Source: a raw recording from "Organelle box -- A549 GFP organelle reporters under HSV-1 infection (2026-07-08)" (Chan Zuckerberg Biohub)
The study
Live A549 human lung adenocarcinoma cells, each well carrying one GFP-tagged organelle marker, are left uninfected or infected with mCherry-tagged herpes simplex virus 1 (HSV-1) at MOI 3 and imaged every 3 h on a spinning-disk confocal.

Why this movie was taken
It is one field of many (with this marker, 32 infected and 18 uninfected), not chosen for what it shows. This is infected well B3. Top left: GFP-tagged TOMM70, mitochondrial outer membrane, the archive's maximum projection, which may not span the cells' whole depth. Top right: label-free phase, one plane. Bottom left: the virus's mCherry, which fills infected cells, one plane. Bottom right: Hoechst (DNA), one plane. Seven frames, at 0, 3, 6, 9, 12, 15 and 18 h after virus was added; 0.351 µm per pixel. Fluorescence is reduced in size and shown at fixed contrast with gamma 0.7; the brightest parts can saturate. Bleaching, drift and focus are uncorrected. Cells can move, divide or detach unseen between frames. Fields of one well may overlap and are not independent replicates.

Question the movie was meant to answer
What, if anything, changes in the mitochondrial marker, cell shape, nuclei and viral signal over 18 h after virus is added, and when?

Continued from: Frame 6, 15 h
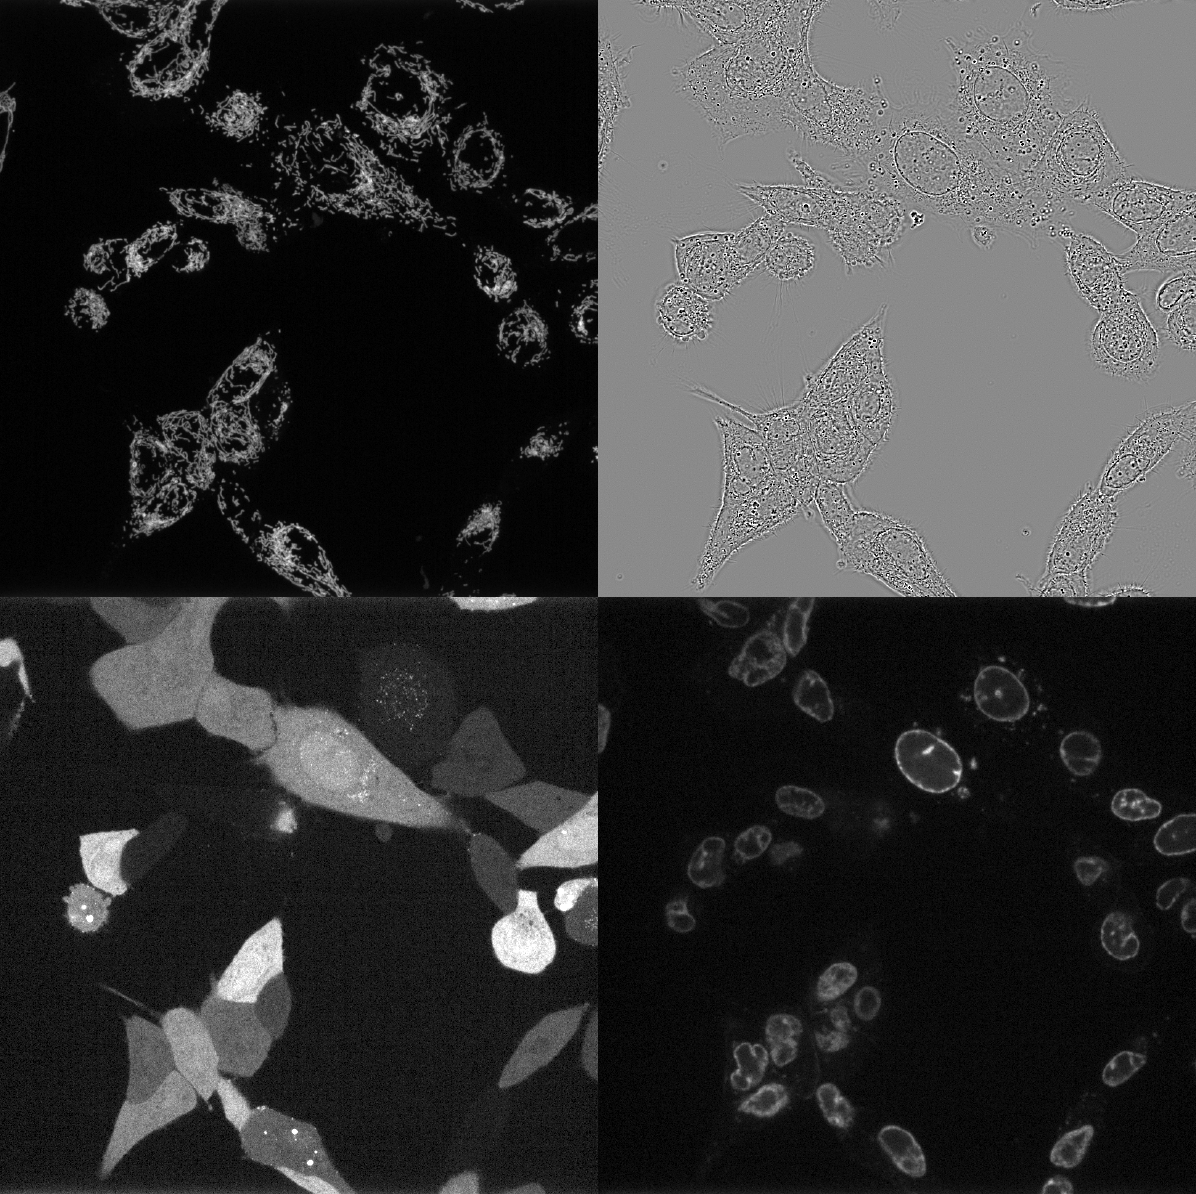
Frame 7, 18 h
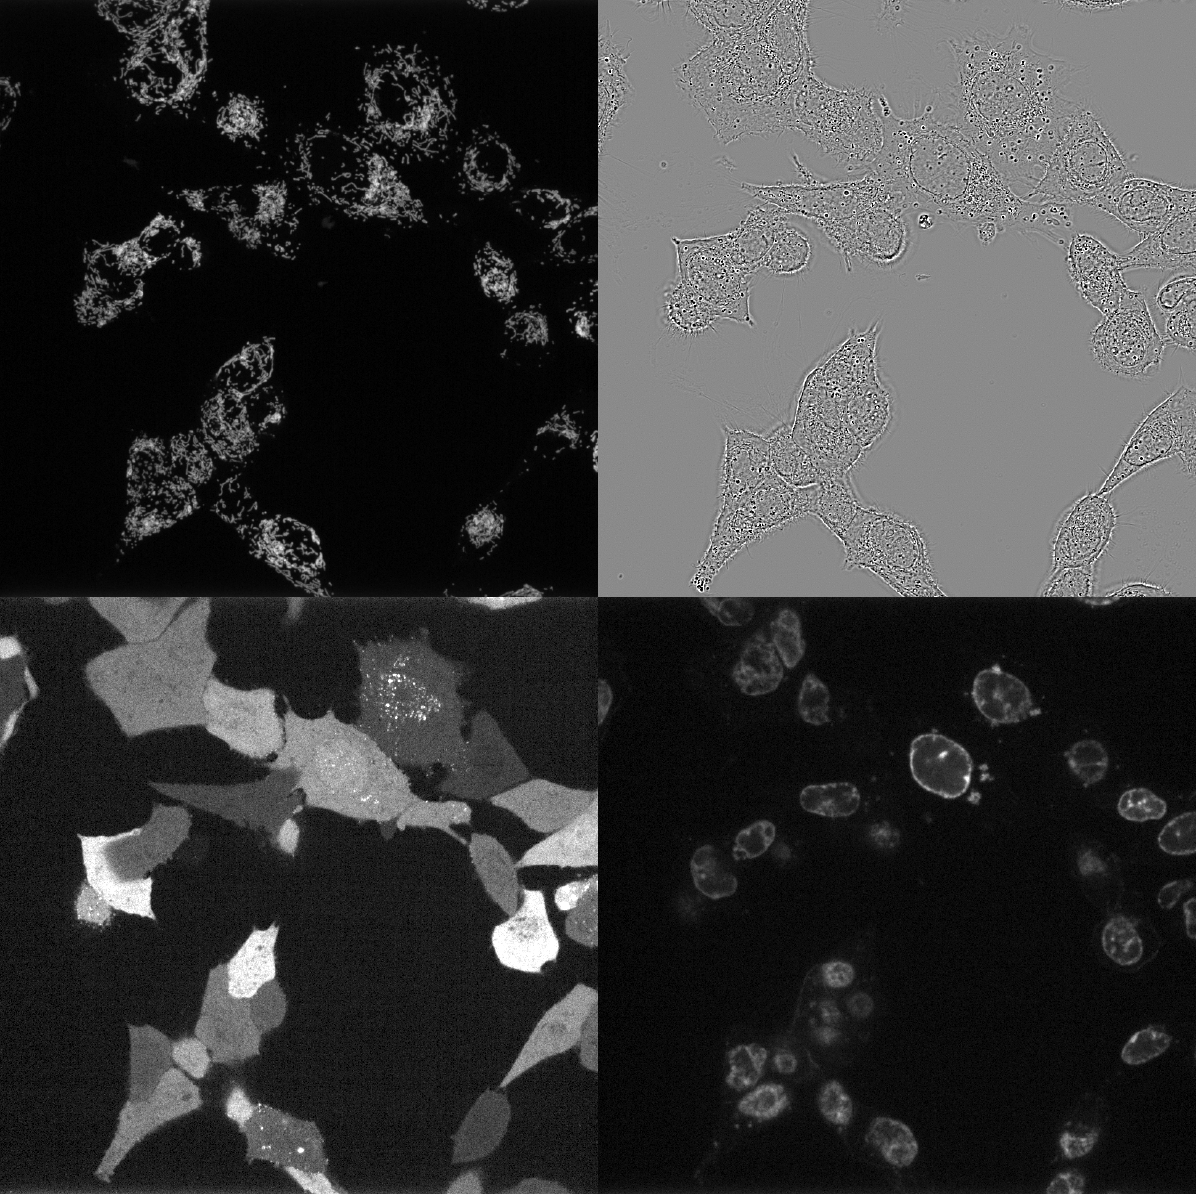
Late infection is now reshaping nearly every cell. Across the field the connected mitochondrial pieces shorten by about a fifth in these 3 h, and they are now clearly shorter than at virus addition; fragmentation at 18 h of HSV-1 infection is also reported in human monocytic cells (PMC8609356). The elongated cell beside the central neighbour, barely positive at 15 h, is now evenly filled with mCherry; its tubules have given way to short pieces and clumps, some perhaps from an overlapping neighbour, beside a nucleus about a third larger in outline, with dark zones. The large spread cell brightens, its puncta enlarge while still lying mostly over the nucleus, and its edge draws in to spikes, probably retraction fibres. Viral protein aggregates in or on the nucleus are the likelier reading, though vesicles above it are possible.

The central neighbour has shortened, and its mitochondria have gathered on one side of the nucleus, probably as its cytoskeleton and adhesions reorganise. An mCherry-filled extension with few mitochondria lies where its tapered end was, either a constricted tail still joined to it or a neighbouring cell. Lower-island mitochondria look shorter, and the compact cell there has contracted further, losing its fibre. At the island's side, the brightest cell has spread further.

A haloed round body now coincides with the first positive cell's mCherry and blurred DNA, which supports rounding out of plane rather than detachment. Cells cover about 48% of the field, although the number of nuclei in view has hardly fallen.

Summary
HSV-1 delivers its genome to the nucleus, where replication compartments are known to displace chromatin while viral genes are expressed (PMC5378911). At 0 h these A549 cells showed only background mCherry, mostly textured nuclei, and TOMM70-marked mitochondria ranging from long tubules to dots. Several networks lengthened by 3 h, before detectable viral expression. mCherry appeared in one cell by 6 h, in cells holding about 20 of some 32 nuclei by 9 h, and at least weakly in nearly all by 15 h, with very uneven strength.

The island began retracting and splitting by 6 h, when only one cell was visibly positive. Nuclear reorganisation was clear in several cells from 9 h and general by 15 h, with chromatin in rims and strands around dark zones. Mitochondria became shorter and more scattered from 9 h in some cells and across the field by 18 h, though many cells kept TOMM70-positive networks. Individual cells rounded, retracted or lost processes at different times, and some respread. The first positive cell probably rounded out of plane; widespread cell loss was not evident.

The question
The movie answers largely, once set beside three uninfected and two other infected fields. Reporter onset falls between 3 and 6 h, broad expression by 9 h and near-complete positivity by 15 h. Chromatin margination follows from 9 h, peaks at 17 of 18 well-resolved nuclei at 15 h, and is only occasional in uninfected fields. Cell shape diverges from control early: coverage here fell from about 62% at 3 h to 48% at 18 h with few nuclei lost, and it fell in all three infected fields from 6 h, while uninfected fields kept spreading and gaining nuclei to 87–98% cover. Retraction is therefore associated with infection across fields and precedes visible reporter in most cells, even though single rounded or blebbed cells cannot be classified by shape alone. Mitochondrial change is biphasic: a modest lengthening at 3 h in the infected but not the uninfected fields, then shortening between 9 and 18 h that exceeded the small drift in uninfected fields. In other cells HSV-1 is reported to elongate mitochondria at 4–12 h (PMC11045090) or to fragment them by 18 h (PMC8609356). TOMM70 abundance cannot be judged, because TOMM70 and Hoechst also dim in uninfected wells, and few wells were compared.

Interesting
1. Nuclear remodelling was not proportional to mCherry. The central neighbour and two rounded cells at 9 h, and the spread cell at 15 h, had marginated chromatin with weak reporter. Replication may advance while reporter stays low, or thin cells may look dim. Moderately sure; test by staining ICP8 and measuring reporter per cell volume.

2. The spread cell gained mCherry puncta at 15 h that enlarged by 18 h, despite its dim cytoplasm, and about four in five lay within the nuclear outline. They are probably viral protein aggregates or assembly sites in or on the nucleus; vesicles lying over it are less likely. Tagged capsid protein can aggregate in nuclei (PMC3432071), but which protein carries mCherry here is not stated. Their position is clear in one plane, their identity uncertain. Test with z-stacks, capsid and lamin staining, and LAMP1.

3. Rounding and blebbing were sometimes reversible: a cell rounded and dimly positive at 9 h was angular by 15 h and more spread by 18 h while its mCherry became among the brightest, and a blebbed cell smoothed as its mCherry first appeared. Infected cells may re-establish adhesion, rather than progress steadily to detachment. Moderately sure, since identity is tracked across 3 h gaps; test with imaging every few minutes and a labelled focal-adhesion protein, alongside uninfected cells.

